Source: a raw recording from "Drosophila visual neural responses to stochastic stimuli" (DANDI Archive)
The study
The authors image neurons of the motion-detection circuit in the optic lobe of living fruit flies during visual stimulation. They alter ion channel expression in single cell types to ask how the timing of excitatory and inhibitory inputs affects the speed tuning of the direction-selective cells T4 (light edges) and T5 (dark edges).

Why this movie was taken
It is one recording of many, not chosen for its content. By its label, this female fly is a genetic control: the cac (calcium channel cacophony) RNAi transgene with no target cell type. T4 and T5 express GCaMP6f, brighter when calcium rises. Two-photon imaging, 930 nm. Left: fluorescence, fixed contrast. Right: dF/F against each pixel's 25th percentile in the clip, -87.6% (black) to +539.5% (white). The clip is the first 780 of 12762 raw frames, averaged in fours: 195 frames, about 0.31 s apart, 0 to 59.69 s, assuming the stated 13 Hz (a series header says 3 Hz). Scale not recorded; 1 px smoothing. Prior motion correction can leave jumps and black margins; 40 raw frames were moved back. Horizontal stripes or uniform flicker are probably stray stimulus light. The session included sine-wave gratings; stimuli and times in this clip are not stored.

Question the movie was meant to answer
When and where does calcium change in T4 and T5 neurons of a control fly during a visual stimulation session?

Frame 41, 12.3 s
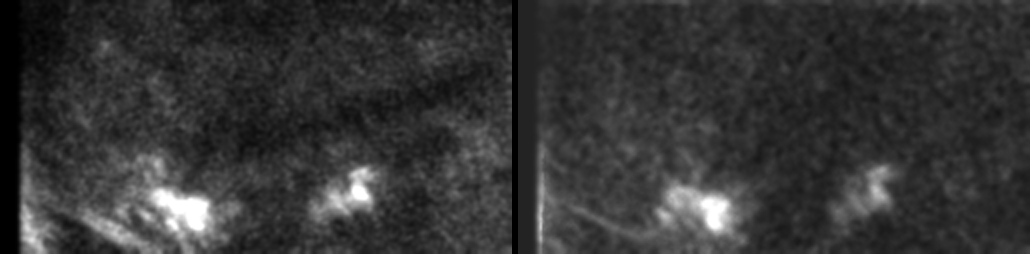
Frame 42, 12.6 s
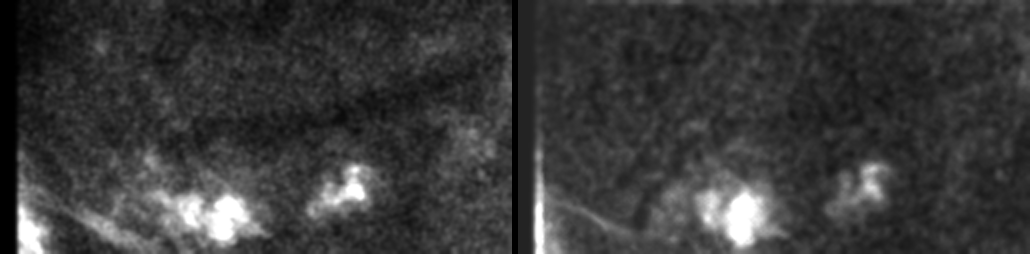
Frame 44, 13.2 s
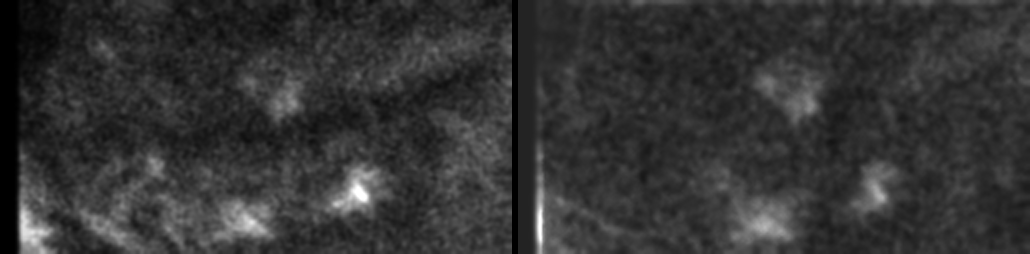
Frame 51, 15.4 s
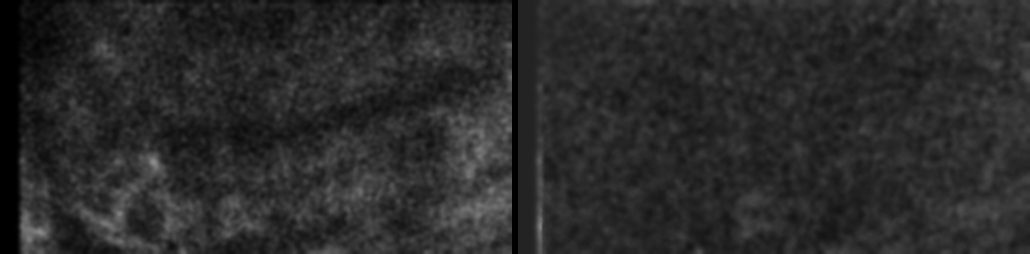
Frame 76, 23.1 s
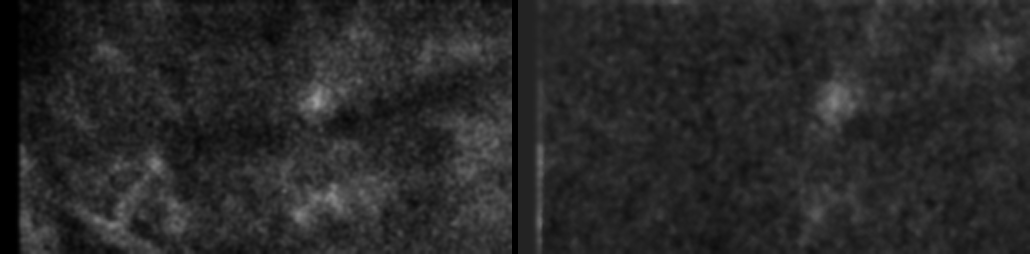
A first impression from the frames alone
Opposite sweeps may run along parallel, offset tracks rather than the same neurites. Seen: in the outward sweep the strong group near the loop (12.3-12.6 s) lies deep in the lower band. In the margin-ward sweep the ring-like cluster at 34.5 s lies at about the same distance from the margin but clearly closer to the dim strip, by much more than the tissue slips. Near the margin, the 35.1 s focus also looks set inward of the 23.7 s pair. Known: opposite preferred directions of T4/T5 end in adjacent lobula plate layers, whereas the dendrites of the four subtypes are intermingled. Inference: each direction may drive its own sublayer, which would suggest terminals rather than dendrites and would modify the summary's claim that the same sites are visited in reverse. The deeper lower-band focus is also active at 33.5-33.8 s, so the separation is not complete.

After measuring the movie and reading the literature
Opposite motion sweeps run in parallel offset bands
When activity in a fly's motion-sensing cells sweeps one way and later the other way across the imaged tissue, the two sweeps follow neighbouring, partly overlapping bands rather than the same sites, as expected from the known layers where cells preferring opposite directions end.

Two tests cannot be run here: matching the sweeps to the stimulus log, and labelling the tissue as lobula plate. Direction, polarity and layer names are therefore inferred.

T4 and T5 subtypes preferring different directions end in four stacked layers of the lobula plate (PMC5582866). If the movie shows terminals, opposite motions should travel along neighbouring bands; if it shows intermingled dendrites, the same sites should be visited in reverse.

The bands are offset. After registration the outward sweeps at frames 38-44 and 77-82 follow one arc. The margin-ward sweeps at 111-116 and 151-157, the second not named in the finding, follow another, 10-25 px nearer the dim strip. All 4 opposite-direction comparisons differ by 23-28 px in depth and the two same-direction ones by under 2 px. Changing window, baseline or estimator leaves 17-30 px. Residual shifts are at most 5 px.

The split is graded. The deep loop site reaches dF/F 4.5 and 2.0 outward and 0.7 in the last margin-ward sweep, but 2.7 in the first margin-ward sweep, where it rises before the ring. One outer margin site also responds in both directions.

The six flies share the event times (correlation 0.62, shuffle maximum 0.26). In all six, 24 of 24 sweeps run in the expected direction and 24 of 24 opposite-direction comparisons put the outward band deeper, also with one automatic window. Evidence against a perfectly clean rule: same-direction bands differ by 8-11 px in three flies; rec_15982201 has two opposite offsets no larger than that; rec_15983066 is weak with the automatic window; whole-window map correlations fail in two flies. Two of the six carry manipulations in CT1 or Mi1, so the offset does not require the control genotype; no effect of genotype was tested.

The best reading is retinotopic travel in two adjacent direction layers of T4/T5 terminals, about 87% likely. Stimuli that differ in polarity or height remain the main rival. Averaging and smoothing would blur the bands together rather than separate them, and the change panel's baseline is not the cause, since I recomputed it from fluorescence.

The source paper could not be opened. The nearest paper opened, PMC8769539, already maps direction tuning by layer and retinotopic position in T4/T5 terminals. Nothing new in principle remains. The finding is real, repeats in six of six flies, and corrects the earlier claim that the same sites are simply visited in reverse.

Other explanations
1. Tissue or depth movement moving one track onto another: about 3%. Residual in-plane shifts are at most 5 px against 17-30 px. Landmark correlation is 0.73-0.84 during sweeps, somewhat below the quiet 0.83-0.88, so a small focus change is possible; it would have to alternate with sweep direction in six flies.

2. The sweeps differ in polarity or elevation as well as direction (for example ON and OFF dendrites in separate neuropils, or stimuli at different heights): about 7%. The two epochs of each direction share a band in the main fly, but without the log this cannot be tested directly. The 8-11 px same-direction differences in three flies could come from this.

3. The same neurites visited in reverse (the earlier claim): not supported as the main account (about 3%), since opposite-direction maps correlate at -0.12 to 0.35 against 0.48-0.78 for same-direction maps. Partial overlap remains.

4. Stray light or noise: rejected for the main clip; localised peaks of dF/F 1-5 against noise 0.05-0.09.

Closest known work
Nearest opened: PMC8769539. GCaMP6f in T4/T5 terminals with moving ON and OFF edges; layers A and B hold average front-to-back and back-to-front tuning, with retinotopic tuning maps. Same signal and layout; it had a known stimulus and per-terminal tuning, which this clip lacks.

PMC5582866 (opened): states that T4/T5 project by preferred direction to layers 1-4, citing Maisak et al. 2013. Same principle, different experiment.

PMC5047565 (opened): T4/T5 terminal maps for four cardinal directions, GCaMP5 and gratings. Same idea, coarser maps.

Maisak et al. 2013: not opened, search did not return it.

Left as new: nothing in principle; only a within-clip demonstration in these six recordings.

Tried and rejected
Slip or focus change as the cause. Reverse order on the same sites. Hand-set windows as the cause: offset kept in 8 windows, 2 baselines, 2 estimators and one automatic window. Whole-window map correlation separates directions in the main movie, rec_15982636 and rec_15982274, weakly in rec_15982201, and not in rec_15982643 or rec_15983066. Repeat of A and B later in the clip: not available; the cycle looks about 158-161 frames long, so the clip ends first. Left columns of sweep B after frame 80-81 are lost to black margins and were left out. Not runnable: alignment with the stimulus log, the remaining 12,000 raw frames, anatomical layer label.

Excerpting and averaging: averaging four raw frames (0.31 s) and 1 px smoothing can blur peak times and bands by a few px, which would merge rather than separate two bands. The 25th-percentile baseline does not create the offset: I recomputed from fluorescence with pre-event and quiet-period baselines. A 60 s excerpt limits each direction to two sweeps per fly.

